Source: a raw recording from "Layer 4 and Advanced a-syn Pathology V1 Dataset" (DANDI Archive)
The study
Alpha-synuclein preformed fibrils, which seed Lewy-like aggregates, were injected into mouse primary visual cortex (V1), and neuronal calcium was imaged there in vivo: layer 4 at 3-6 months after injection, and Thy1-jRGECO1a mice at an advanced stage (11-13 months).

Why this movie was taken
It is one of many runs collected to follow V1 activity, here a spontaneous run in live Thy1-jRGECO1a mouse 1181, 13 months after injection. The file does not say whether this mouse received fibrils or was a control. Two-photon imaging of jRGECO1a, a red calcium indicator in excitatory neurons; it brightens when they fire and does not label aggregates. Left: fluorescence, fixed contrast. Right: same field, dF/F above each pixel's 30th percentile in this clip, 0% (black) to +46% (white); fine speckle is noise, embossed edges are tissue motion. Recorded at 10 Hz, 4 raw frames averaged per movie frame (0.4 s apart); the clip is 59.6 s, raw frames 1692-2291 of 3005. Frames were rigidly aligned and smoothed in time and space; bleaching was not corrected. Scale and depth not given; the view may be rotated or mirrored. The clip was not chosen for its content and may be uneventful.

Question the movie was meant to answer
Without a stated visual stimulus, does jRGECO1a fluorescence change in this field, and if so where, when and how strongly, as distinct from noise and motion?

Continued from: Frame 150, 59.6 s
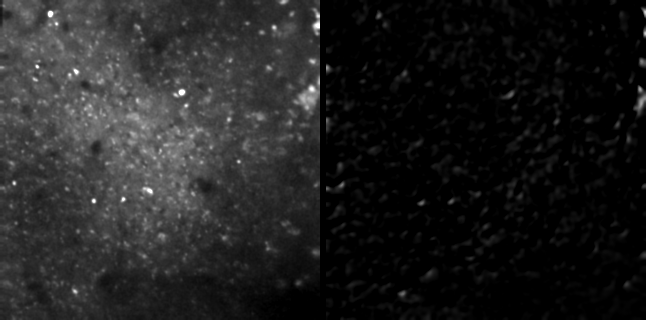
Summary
Excitatory neurons in V1 admit calcium when they fire, and jRGECO1a brightens until pumps and buffers clear it. Here the neuropil, a mesh of dendrites and axons, brightened together nine times, peaking near 4.0, 9.2, 12.4, 26.0, 32.8, 38.8, 42.8, 50.8 and 56.0 s. Each glow was strongest in the same corner and mostly faded within about a second, though a weak patch after the third lasted until about 15.6 s. Gaps ranged from about 3 to 14 s, so the recurrence was irregular, as with bouts of arousal, shared input or body movement.

Around five glows (4.0, 12.4, 32.8, 38.8, 42.8 s) puncta lost contrast, which suggests the brain slipping in depth, but sometimes before or after the peak. At 9.2, 26.0, 50.8 and 56.0 s most puncta brightened slightly instead, and their dark centres were only relative. Near 47 to 48 s puncta lost as much contrast with no corner glow. Sideways shifts also occurred without any glow. No soma showed a clear transient. The quiet floor fell by about 4% over the clip, where slow bleaching may contribute. Movement is real but does not account consistently for the glows; shared neuropil calcium remains equally possible.

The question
The movie answers this partly. Fluorescence did change without a stated stimulus: nine brief, field-wide glows, about 10-20% dF/F in the strongest corner and a few percent in the middle. The 12.4, 42.8 and 56.0 s frames show this pattern; 26.8 s shows the return to floor. These smooth rises recur with nearly the same layout, so noise alone does not explain them.

Neither cause is excluded. The fast fade does not argue against calcium, since Thy1-jRGECO1a signals halved in about 0.11-0.18 s in other V1 work (PMC6181368). Depth movement can change the brightness of small structures without activity (PMC7318612). The stronger lateral-edge signals (0.0, 12.4 s) carry dark flanks, and the grain at 59.6 s is slanted edges, so both fit displacement. Another spontaneous run from this mouse, in what looks like a different field, has equally brief glows favouring the same corner of the image, which hints at something tied to the preparation or optics as well as to brain state; that run also contains a clear compact, cell-like transient, of a kind absent here. Spontaneous firing is therefore not demonstrated, and fibril effects cannot be judged.

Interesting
1. The neuropil glows always favoured one corner. Denser shared input there could cause this, as could tilted tissue moving in depth or diffuse out-of-focus light. Confidence: high in the pattern, low in its cause. Test: record pupil and running, add a calcium-insensitive marker, and use a z-stack to predict what depth shifts alone would do.

2. A neuropil patch below mid-field outlasted the third glow, taking about 1 s to lose half its gain, and more faintly the fifth. That is slower than the indicator, so its dendrites and axons might receive longer input or clear calcium slowly; local settling is equally plausible. Confidence: low. Test: faster, depth-corrected imaging of the same patch over many runs.

3. Many compact puncta stayed bright throughout and never fired convincingly. They may be lysosomes holding poorly responsive indicator, as reported for jRGECO1a (PMC4846379), or, in an old mouse, autofluorescent lipofuscin. Confidence: moderate that they do not report firing, low on identity. Test: compare emission spectra and unlabelled littermates, then stain for LAMP1 and phosphorylated alpha-synuclein to see whether they relate to pathology.

